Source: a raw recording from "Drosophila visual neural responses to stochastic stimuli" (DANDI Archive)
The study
The authors change ion channel expression in single cell types of the fly motion-detection circuit and ask how the timing of the inputs to the direction-selective T4 (light edges) and T5 (dark edges) cells sets the speed tuning of motion detection. T4 receives excitation from Mi1 and Tm3 and inhibition from Mi4 and the amacrine cell CT1.

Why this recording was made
It is one of a collection of two-photon recordings of Mi1 neurons in control and manipulated flies. This living female Drosophila carries RNAi against the sodium channel para in Mi1. Mi1 expresses GCaMP6f (brighter when calcium rises; 930 nm excitation). One fluorescence panel; no label names the structures in view. The session used visual stimuli, but what was shown during this clip is not stored; horizontal stripes or uniform flicker are probably stray stimulus light. The clip is an excerpt (raw frames 4345-5124 of 11577), 4 frames averaged into one, about 0.31 s per frame, 0 to 59.69 s from the clip start, assuming the stated 13 Hz (the series header says 3 Hz, taken to be an error). Frames appear already motion-corrected, so black margins and jumps can occur; 1 px smoothing, fixed contrast, enlarged 2x; bleaching not corrected. Scale not recorded. Not chosen for its content; may be uneventful.

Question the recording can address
Does Mi1 fluorescence change during the clip, and if so where, when and how uniformly across the labelled structures?

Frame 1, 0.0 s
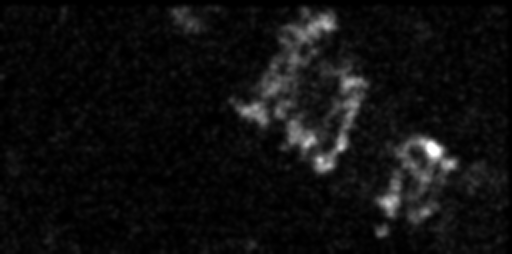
Mi1 neurons carry the light-edge signal across the fly's medulla, roughly one cell per visual column. Work elsewhere shows that L1, the lamina neuron upstream of Mi1, releases glutamate and inhibits Mi1 when light dims. A brightness increase lifts inhibition, so Mi1 depolarises, calcium enters, and its terminals release acetylcholine onto T4 dendrites in the deep medulla. This sign change is not the work of one synapse. Losing the glutamate-gated chloride channel throughout the fly abolishes light-on responses, but losing it in Mi1 alone does not, and GABA receptors also contribute [PMC6845231]. T4 compares Mi1 excitation with Tm3 excitation and with Mi4 and CT1 inhibition, so the speed of Mi1's response helps set which motion speeds T4 prefers. Mi1 signals largely through graded voltage changes, but para sodium current may amplify or quicken them. RNAi against para in Mi1 tests that contribution, and GCaMP6f reports the resulting calcium only as a slower proxy for voltage.

In this optical section the Mi1 neurites appear as two main groups of beaded, looping processes, with a much fainter third patch. They are probably columnar arbors cut at different angles or depths; the medulla layer cannot be assigned. Most show modest GCaMP6f signal, while one compact spot in the smaller group is far brighter. That spot could hold more calcium, more indicator or more densely packed membrane, and one frame cannot separate these. This frame is therefore a baseline of unknown activity, with the stimulus also unknown.

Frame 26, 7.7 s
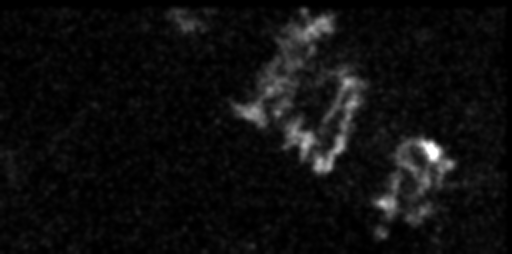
Mi1 calcium probably falls and recovers in the smaller group of arbors during these eight seconds. The whole group brightens slightly to 3.7 s, loses nearly 40% of its fluorescence by 5.8 s, and is back near its starting level by about 7 s. The compact spot, the loop beside it, the far bead and the fine neurites all dim by similar proportions while keeping their pattern. Such a uniform change is what a calcium fall shared through one cell's branches would give; a small tilt taking only this group out of focus is not excluded. In Mi1, stimulating L1 lowers calcium [PMC6079023], so darkening in this column's view could do this, but the stimulus is unknown.

The half of the larger group nearest the smaller one, including its long neurite, also dims by some 15-20% between 2 and 6 s and brightens again from 6.8 s, on a different time course. The far half stays almost level. No change is therefore shared by all the labelled arbors. The spot remains the brightest Mi1 structure throughout, longer than a single GCaMP6f transient would last, so dense membrane, high indicator content or sustained calcium remain possible.

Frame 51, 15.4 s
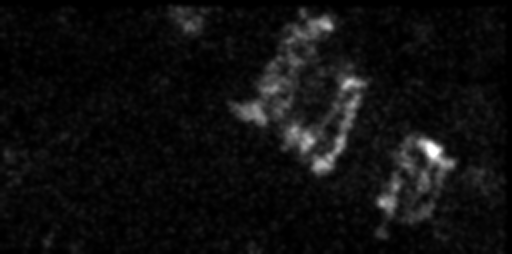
Mi1 fluorescence recovers fully in the smaller group and is slightly above its starting level from about 9 to 14 s, with no dip as deep as the one near 5.8 s. By 15 s the whole group is roughly 15-20% dimmer than at 12-13 s, which is why the loop beside the spot looks less distinct. The half of the larger group nearest the smaller one does not follow: it is bright at 8-9 s, lower by 12 s, and starts to brighten again at 15.1-15.4 s. The far half stays nearly level. Each Mi1 samples roughly one visual column, so a large, sustained change in light over the whole field should shift many arbors together, and that pattern does not appear.

The compact spot stays brightest through 15.4 s, which favours dense membrane, high indicator content or steadily raised calcium over one transient. Its centre is at the display's ceiling in most frames, so calcium changes are understated there and are read better from the neighbouring neurites. The outlines of those neurites hardly change once successive frames are aligned and averaged, so their frame-to-frame variation is mostly noise and jitter.

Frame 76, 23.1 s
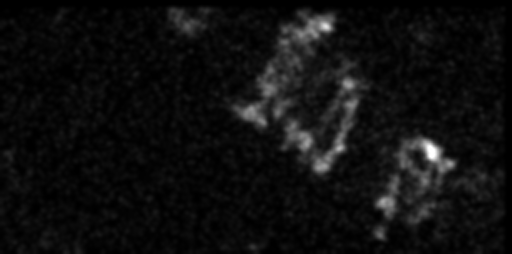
Mi1 calcium probably rises for about two seconds in part of the larger group. The half nearest the smaller group, made up of the long neurite and the beaded cluster at its foot, brightens by about 20% to reach a peak at 15.7-17.2 s, then falls back by 18 s. Brightening spreads along both the neurite and the cluster but stops where the far half of the group begins, which shows no such rise. A local boundary like this fits separate Mi1 cells serving different columns, so the larger group probably contains at least two. Movement of the tissue would not readily follow that boundary.

The smaller group does not share the rise; it declines slowly, and its loop and bead are mostly dimmer at 20-23 s than at 15.7 s, apart from a brief brightening of the bead at 21.8 s. The long neurite is also dimmer at 21.8-23.1 s, some 25-30% below its peak. Some slow loss may be bleaching. The compact spot remains brightest. Whether the brief rise answered a light increase, and whether losing para weakened it, cannot be told without the stimulus.

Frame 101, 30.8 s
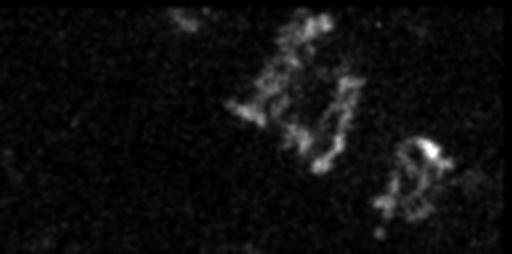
Mi1 calcium in the smaller group probably dips briefly again: the whole group is about 15% dimmer at 23.4-23.7 s than in the frames around it, recovers at 24.0 s and climbs to its highest level of this stretch at 29.8 s, before easing by 30.8 s. The half of the larger group nearest it changes at other times, bright at 23.4-24.0 s, lower at 25.5-26.8 s and higher again at 27-28 s, while the far half stays nearly level. Thirty seconds have therefore passed without a response shared by all the arbors, but with different small fluctuations in the different parts. The frames at 23.4-23.7 s include a sizeable shared displacement, so motion may add to that dip. The spot's apparent lengthening along its rim does not survive averaging of aligned frames.

A steady average need not mean silent cells. In other flies, Mi1 responds to light changes within roughly a tenth of a second, so rapid flicker, if shown, would largely cancel within each averaged frame. The effect of losing para on response timing therefore remains untested here.

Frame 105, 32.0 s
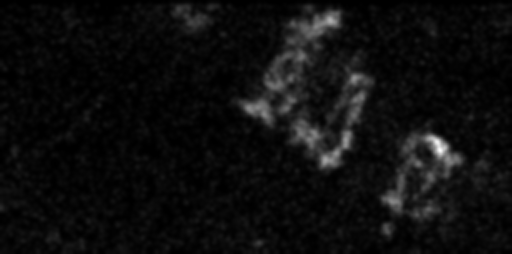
The smaller group of Mi1 arbors dims by about 10% between 30.8 and 32.0 s, from a level already below its 29.8 s peak. The compact spot loses most, and the bead also dims, while the loop fluctuates. The near half of the larger group falls by some 15%, and the far half only slightly. A calcium decrease could do this, but the neurites are unusually blurred at 31.7 s in both groups, so motion within the averaged frame probably contributes.

Both groups also shift together by 32.0 s, mostly over the last two averaged frames. A calcium signal cannot move several separate neurites in step. Similar shared jumps have occurred since the start, and they follow the blank margins left by motion correction, so the correction itself probably produces much of the shift. Contractions of the head muscles, proboscis or gut can tug on a living fly's brain and may have prompted the correction, but the frames do not show how far the tissue moved. No population response to light is evident.

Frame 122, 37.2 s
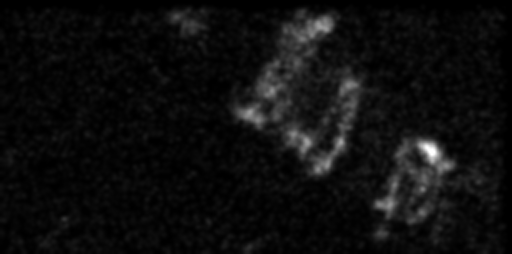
The smaller group of Mi1 arbors reaches its dimmest point at 32.3 s, about a fifth below 30.8 s, and recovers by 32.9 s. The spot, loop and bead all take part. That frame is also the least faithful to the group's usual pattern in the whole minute, and the larger group is smeared too, so motion within the averaged frame is a likely cause; a brief calcium dip is not excluded. The small ring seen in the larger group at 32.0 s dissolves into a mesh of neurites, again within frame-to-frame noise and jitter.

From 33 to 37.2 s the smaller group holds a fairly steady level, and neither the long neurite nor the beads show a sustained rise. The near half of the larger group stays lower than at 28 s. The spot's persistence for over four seconds suits stable membrane, high indicator content or tonic calcium better than one transient. Another shared displacement between 36.3 and 37.2 s changes no group's calcium signal visibly. Whether para loss weakens Mi1's light response remains open.

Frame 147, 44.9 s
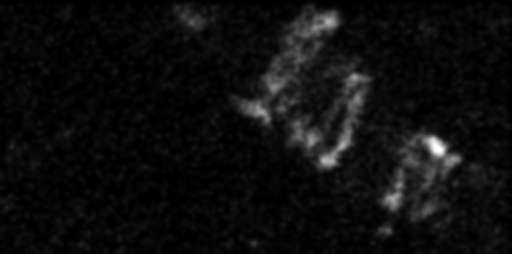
Mi1 calcium probably falls for about three seconds in the smaller group, the largest change so far. Its fluorescence drops by about 40% from 38.5 s to 41.2-41.8 s and mostly recovers by 42.5-42.8 s. Spot, loop, bead and fine neurites dim by similar proportions and keep their pattern, while the larger group shows no matching dip. Drift or tilt would be expected to change which neurites are in section, and averaging the aligned frames shows the same loop and strands before, during and after. A drop in calcium shared through this group's branches is therefore the likelier cause, although a focal change confined to this group is not excluded.

As the smaller group recovers, the half of the larger group nearest it brightens by roughly a quarter between 43.1 and 44.3 s and stays bright to 44.9 s, with no equal rise in the far half. Different Mi1 cells would behave this way if light changed differently in their columns' views, or through activity unrelated to light. Without the stimulus, neither change can be assigned to light or to para loss.

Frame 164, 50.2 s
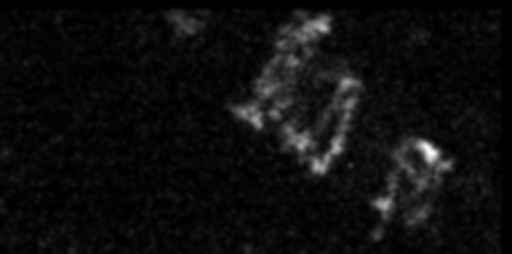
Mi1 calcium probably stays raised in the half of the larger group nearest the smaller one. Its long neurite and the beaded cluster at its foot, brighter since about 44 s, climb further to a peak near 48.6 s, some 30% above their level at 39-43 s, and then fall quickly by 49.8-50.2 s. The far half of the group changes little, so the rise follows one set of neurites rather than the whole field. This rise lasts about five seconds, much longer than one GCaMP6f transient, so it suggests maintained or repeated calcium entry. The thin strand beside the long neurite stays visible through the same period and is fainter at the end, as this predicts.

The smaller group moves the other way. Its compact spot is brightest at about 45.8 s, and the whole group is weaker by 49.2-49.8 s, then partly recovers at 50.2 s. Opposite changes at the same time argue against a change in laser power or light over the whole field. Both groups also shift together in small steps, mostly after 47.4 s, and margins that widen by a similar amount suggest that motion correction adds much of this. Mi1's light response without para remains untested here.

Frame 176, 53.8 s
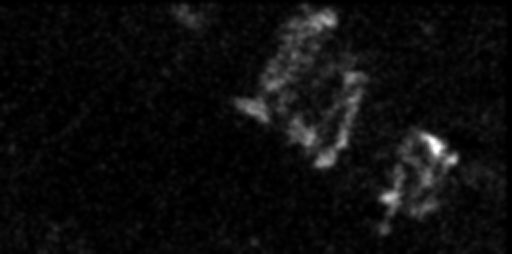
The raised Mi1 signal in the near half of the larger group fades over the first two seconds here, reaching a level at 52.0 s like that before the rise, and only flickers after that. The smaller group has one brief dip. At 53.2 s the compact spot breaks into a dimmer, coarser patch, and the bead and loop in its group fade too; by 53.8 s the spot is a bright, slim arc and the bead is sharp again. GCaMP6f can follow a fall and recovery this fast, so a short drop in Mi1 calcium is possible.

The larger group's beaded neurites also soften at 53.2 s, but the lower stretch of its long neurite stays distinct. A field-wide calcium drop should have dimmed that stretch too. Both groups depart from their usual pattern in this frame, blurring as well as dimming, so brief tissue motion during the averaged frames is likelier. This differs from a dimming in which the arbors keep their pattern. With the stimulus unknown, the dip says nothing firm about losing para.

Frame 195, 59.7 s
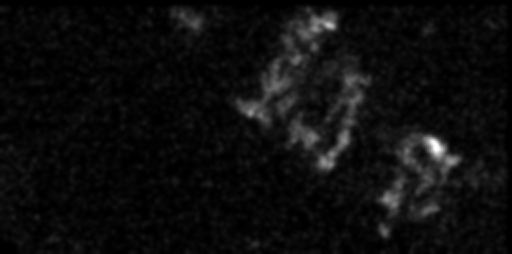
Mi1 fluorescence ends the minute about a fifth below its starting level in all parts of the arbors: the smaller group and both halves of the larger one. A gradual loss this general is most simply bleaching, although a slow calcium fall or focal change could add to it. On top of it, the smaller group's compact spot, loop and bead are weaker together at 55.4-56.0 s and largely recover at 56.3-56.6 s, while the larger group's long neurite barely changes. A brief local calcium dip is possible. The loop and upper neurites look different from frame to frame, but averaging aligned frames shows no lasting change of outline.

The spot's relative brightness throughout the minute fits a stable feature, such as dense membrane, high indicator content or tonic calcium. Across the clip, Mi1 fluorescence changes locally, with separate time courses in the smaller group and in the near half of the larger one, without a recognisable light response. Other recordings of Mi1 in this collection, from control flies and from other para RNAi flies, show far larger swings, so the modest activity here cannot be put down to para loss. That would need the stimulus record.

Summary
Mi1 neurons carry light-edge signals to T4 in the fly's medulla. Other work shows that brightening relieves inhibition, by glutamate from L1 and partly through GABA receptors [PMC6845231], so Mi1 depolarises, calcium enters and acetylcholine release excites T4. Mi1 signalling is largely graded, and para RNAi tests whether sodium current amplifies or quickens it. GCaMP6f reports calcium, a slower proxy for voltage.

Two main groups of Mi1 neurites behaved as three independent parts: the smaller group, and the halves of the larger group near to and far from it. The smaller group dimmed by nearly 40% at 3.7-5.8 s and about 40% at 38.5-41.8 s, recovering within one or two seconds. The near half rose by about 20% at 15.7-17.2 s and 30% at about 44-49 s. The far half stayed nearly level. All three also faded by about a fifth over the minute, probably mainly by bleaching. Shared jumps of position came largely from motion correction, and the brief dimmings at 32.3 and 53.2 s coincided with blur. A compact spot in the smaller group remained brightest.

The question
Yes, Mi1 fluorescence changes, and not uniformly. The clearest changes are the smaller group's two dips and the near half's two rises. Within each part, neurites changed together and kept their pattern, while neighbouring parts did not follow. That fits calcium within separate Mi1 cells better than drift, although a focal change limited to one part is not excluded. No response was shared by the whole field. Two control flies and two other para RNAi flies in the collection, also with unknown stimuli, show swings of 1.5 to 2.8 times their mean. The quietness here is therefore not a signature of para loss. Without stimulus times or a second, calcium-independent label, the movie cannot show whether para loss alters Mi1's response.

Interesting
1. One short stretch of Mi1 neurite, on the rim of a loop, stays far brighter than the rest for the minute, yet dims in proportion when its group dims. It could be a thick neurite cut end-on, packed membrane or tonically raised calcium. Its centre reaches the display's ceiling in many frames, so its changes are understated. A z-stack with a calcium-independent red label would separate structure from calcium.

2. The larger group splits into two halves with unrelated signals, and the boundary is sharp. They are probably arbors of different Mi1 cells, viewing different columns, although the cells cannot be traced here. I am fairly sure of the split and less sure that it is calcium. Dual-colour imaging with local and full-field flashes would test this.

3. Both groups have neurites around dim centres, so unlabelled partners such as other columnar neurons or glia may fill these spaces. The dim centres keep their shape when aligned frames are averaged, but what fills them is a guess. Co-labelling candidate partners, or comparison with the connectome, would test it.

